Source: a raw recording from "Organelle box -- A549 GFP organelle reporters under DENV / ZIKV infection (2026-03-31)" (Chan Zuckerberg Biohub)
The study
Live A549 human lung adenocarcinoma cells, each well carrying one GFP-tagged organelle marker (SEC61B, TOMM20, EEA1, PEX3, CLTA or RAB11A), were imaged in 3D every 6 h on a spinning-disk confocal. Conditions were two uninfected replicate wells, dengue virus and Zika virus. The collection pairs organelle reporters with label-free phase across an infection time course.

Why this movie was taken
It is one field of an uninfected control well (A4), for comparison with other fields, including dengue-infected ones (well C4). No virus was added here. Left panel: GFP-PEX3, marking peroxisomes, as the archive's maximum projection, which may not span the whole cell depth. Right panel: the same field in label-free phase reconstructed from brightfield, one plane. There are 4 frames, at 0, 6, 12 and 18 h after the first frame; 0.352 µm per pixel. Fluorescence is reduced in size and shown at gamma 0.7 with fixed contrast; the brightest parts can saturate. Bleaching, drift and focus are not corrected. Cells can move, divide or detach unseen between frames. The field was not chosen for any event and may be uneventful.

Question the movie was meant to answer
Without virus, how do peroxisome distribution and brightness, and cell number, shape and position, compare across the four time points, if they differ at all?

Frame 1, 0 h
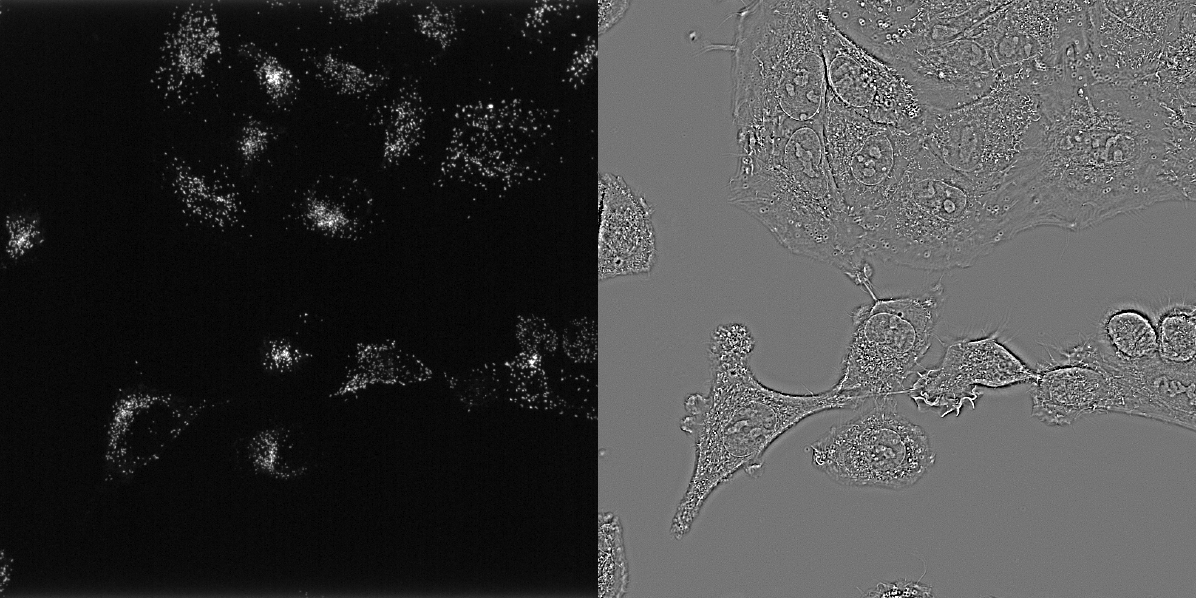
These uninfected A549 lung epithelial cells carry GFP on PEX3, a peroxisomal membrane protein that docks PEX19 to bring other membrane proteins into the organelle. Each punctum is therefore a peroxisome or a tight group of them. Peroxisomes oxidise very-long-chain fatty acids, break down hydrogen peroxide and, through MAVS, support antiviral signalling. In other work, flavivirus capsid proteins bind PEX19 and peroxisome numbers fall in infected cells, although a Zika capsid that cannot bind PEX19 still lowers them (PMC8874546). This well shows how much the population varies without that pressure.

At the start the cells hold abundant, separate puncta with little diffuse signal, so PEX3 is mostly on peroxisomes. Their arrangement differs between neighbours: some cells gather them into a dense cluster near the nucleus, probably around the microtubule-organising centre, while broad, flat cells scatter them widely. In the elongated cell below the island, they curve around a nucleus that excludes them.

Phase shows a cohesive epithelial island with a thin spread margin, and below it looser cells linked by narrow processes. One small cell has a spiky edge, suggesting retraction or active protrusion. Two adjacent rounded cells, both with dispersed puncta, could be daughters finishing division, though loosely attached cells would look similar. Most other cells are spread, with clear nuclei and nucleoli.

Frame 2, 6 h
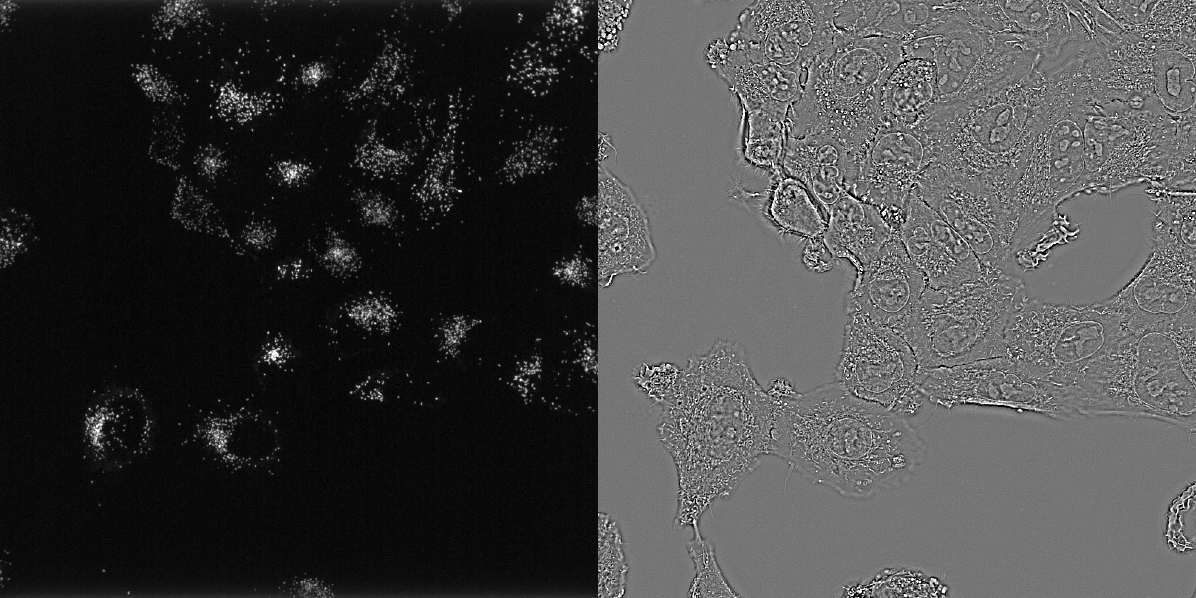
The uninfected cells have remodelled their sheet: the island now reaches the looser cells below through a continuous bridge of spread cells, leaving a rounded bay on one side, and cells cover about 62% of the field instead of 52%. Migration and spreading probably did most of this. More cells occupy the field, but division and cells moving in cannot be told apart across a 6 h gap. The rounded pair is gone and spread cells lie nearby, which fits daughters re-spreading, though detachment is possible. Beside the bay, where one broad cell had scattered its peroxisomes, two nuclei now touch with peroxisomes on their outer sides, one set drawn into a long stream. They may be sisters or one binucleate cell.

The island's outer margin has lost its broad, thin apron. Thick, sharply edged cells there hold fine, dispersed puncta about half as bright as those of neighbours, suggesting retraction or rounding for mitosis; their height could also put some peroxisomes outside the projection. A shrivelled fragment in the bay lacks PEX3 puncta and is probably cell debris.

Elsewhere puncta remain abundant and separate, with no general dimming. Many bridge cells hold compact groups. The elongated and oval cells below have flattened, and both still gather peroxisomes mainly on one side of the nucleus. Peroxisome layout thus varies with cell shape without virus.

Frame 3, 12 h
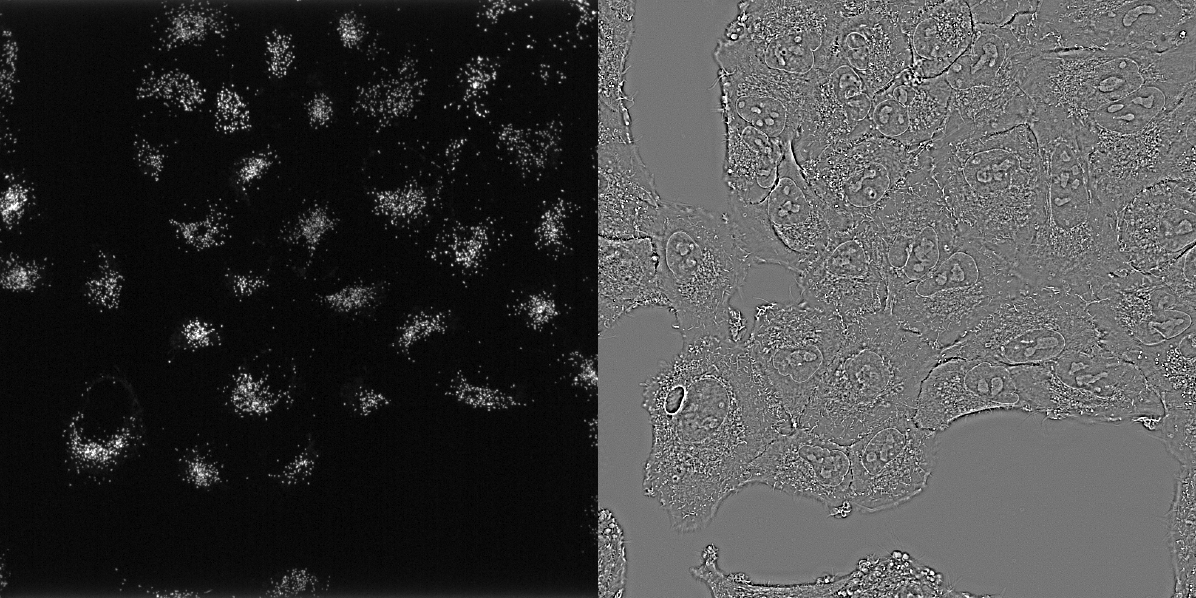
The uninfected cells have filled the bay beside the island with spread, nucleated cells, its debris is gone, and the sheet now covers about 77% of the field. Cells to one side have met the island through a thin lamella, leaving a small hole, and the flat cells below have been incorporated, though a broad gap remains beneath the sheet. Spreading and migration probably drove this. Cell number also appears higher. Near where one of those flat cells lay there are now three cells: two smaller ones side by side and a larger flat one just above. The pair could be daughters of the flat cell, but the larger cell could equally be that cell, so their origin is open. One of the pair carries about twice the PEX3 signal of the other. The thick cells at the island's margin have given way to spread cells, so the rounding there was probably temporary, although replacement is possible.

Peroxisomes remain abundant and separate, without general dimming. Many crowded cells hold them in compact groups beside the nucleus. The long stream seen at 6 h is gone; in that part of the sheet an elongated nucleus has a peroxisome group at one end. In the remaining large flat cell, their crescent has shifted around the nucleus, probably by microtubule-based repositioning. A sharply rimmed body near that nucleus could be a vacuole or debris.

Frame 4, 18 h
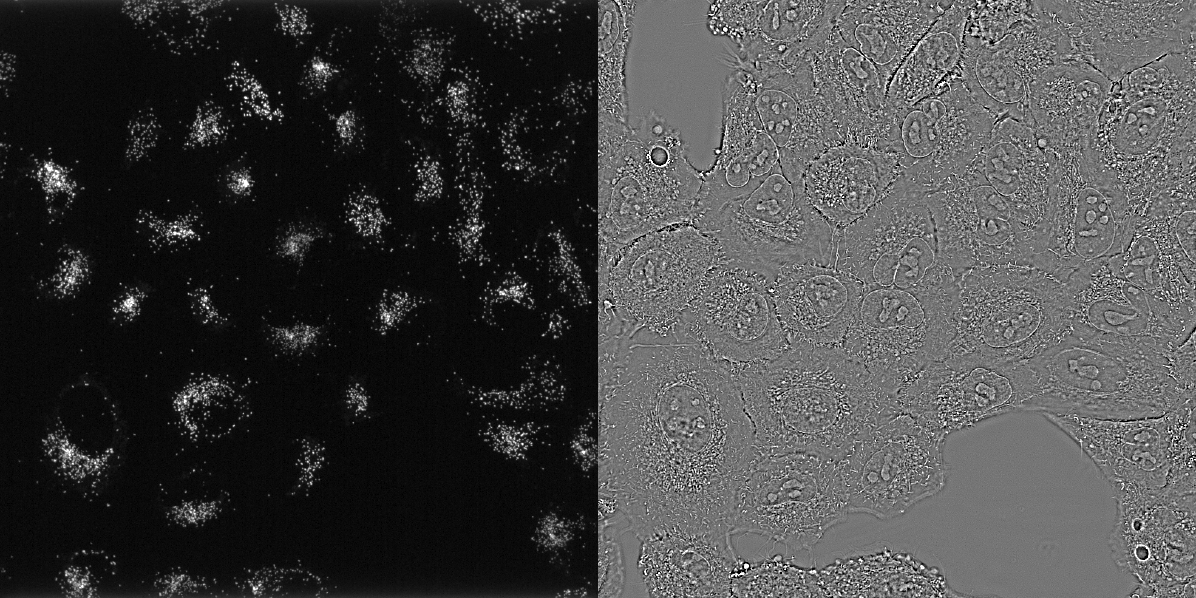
The uninfected cells continued toward confluence and now cover about 88% of the field. The sheet has closed the small hole, the large flat cell and its neighbours cover the free space beside it, and the lower sheet edge has met the cells beneath on one side. One main gap of about 3,900 µm² remains there, with a smaller one beside the island's upper margin. Neighbouring peroxisome groups moved by different amounts toward the filled side, which favours real migration and spreading over simple stage drift.

The two possible daughters remain side by side with separate, unequal peroxisome groups and are now more spread. Above them, a cell's compact cluster has opened into an arc around its nucleus, while the flat cell keeps its crescent. A faint rim around that flat cell's nucleus may be a small PEX3 pool in the ER and nuclear envelope, or out-of-focus signal. A long stream of puncta runs beside an elongated nucleus, perhaps the same cell that lacked it 6 h earlier, and continues toward a neighbour's group. The rimmed body is gone from the flat cell, but similar ones lie in or on other cells, so they are probably transient vacuoles or debris.

Across 18 h, crowding, cell shape and peroxisome layout changed, but puncta per covered area stayed nearly constant and did not dim. The cells therefore expanded their peroxisome population about as fast as the sheet grew. Rearrangement alone would not indicate infection.

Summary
These uninfected A549 cells are migratory epithelial cells that spread and adhere until they form a sheet. Their peroxisomes carry PEX3, a membrane protein that recruits other peroxisomal proteins through PEX19. Kinesin and dynein move these organelles along microtubules in mammalian cells (PMC5888202), so their layout tends to follow cell shape and polarity.

At 0 h a cohesive island lay apart from looser cells, and peroxisomes ranged from tight juxtanuclear clusters to wide scatter. By 6 h spread cells bridged island and loose cells, while thick cells on one margin held fine, dim puncta. By 12 h the bay had filled, that margin had spread again, and two small neighbouring cells, possibly sisters, sat near where a flat cell had been. By 18 h the sheet had closed a small hole and left one main gap and a smaller one. Peroxisome groups rose from about 23 to the low forties by eye. Division and immigration could both contribute; a mean of 21 h between A549 divisions (PMC4964947) would by itself give nearly this rise. Resolved puncta rose about 1.8-fold, so the peroxisome population kept pace with the cells.

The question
The movie answers most of this for one field. Cell number and coverage rose across all four frames, coverage from 52 to 62, 77 and 88%, and cells went from isolated or elongated shapes to broad or polygonal ones within a sheet. Peroxisomes were redistributed without a consistent direction: crowded cells at 12 h mostly held compact groups, but arcs, a crescent and a long stream coexisted with them at 18 h. Brightness did not decline: PEX3 signal per covered area rose by only about 8%, and puncta stayed equally bright at 57–61 per 1,000 µm², although the 6 h margin cells were dim. Two other uninfected fields, one from a second well, also held signal per covered area nearly constant while filling in. A single dengue-well field behaved alike, but nothing there reports which cells were infected. Saturation, focus, crowding of puncta and limited projection depth still hide small changes and true numbers per cell. Six-hour gaps leave cell identities and divisions uncertain, and these few fields cannot test an infection difference.

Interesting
1. One cell, elongated at 0 h and probably the same flat cell from 6 to 18 h, became very large, with a large nucleus, a peroxisome arc or crescent and faint diffuse PEX3 throughout, a rim by 12 h. Its PEX3 signal rose about 1.8-fold. It could be growing normally toward division, polyploid or senescent, with some PEX3 in the nuclear envelope or ER. Confidence is moderate for its growth, low for the cause. Longer imaging, DNA content, β-galactosidase staining and an ER marker would test this.

2. The two small neighbouring cells each held a peroxisome group at 12 and 18 h, one with roughly twice the PEX3 signal of the other. In dividing human cell lines, peroxisomes gather at the spindle poles and are thought to be shared equally (PMC2633614), so the cells may be unequal sisters, may have diverged since, or may be unrelated. Confidence is low that they are sisters, because a larger neighbour could be the original flat cell. Imaging every 5–10 minutes with 3D peroxisome counts would test it.

3. Thick margin cells at 6 h had dim, dispersed puncta, and spread cells occupied that margin by 12 h. This could be reversible contraction, mitotic rounding or replacement, with dimness caused by cell height or low PEX3 expression. Confidence is low. Faster full-depth imaging with a chromatin marker and a second peroxisome marker would separate these.

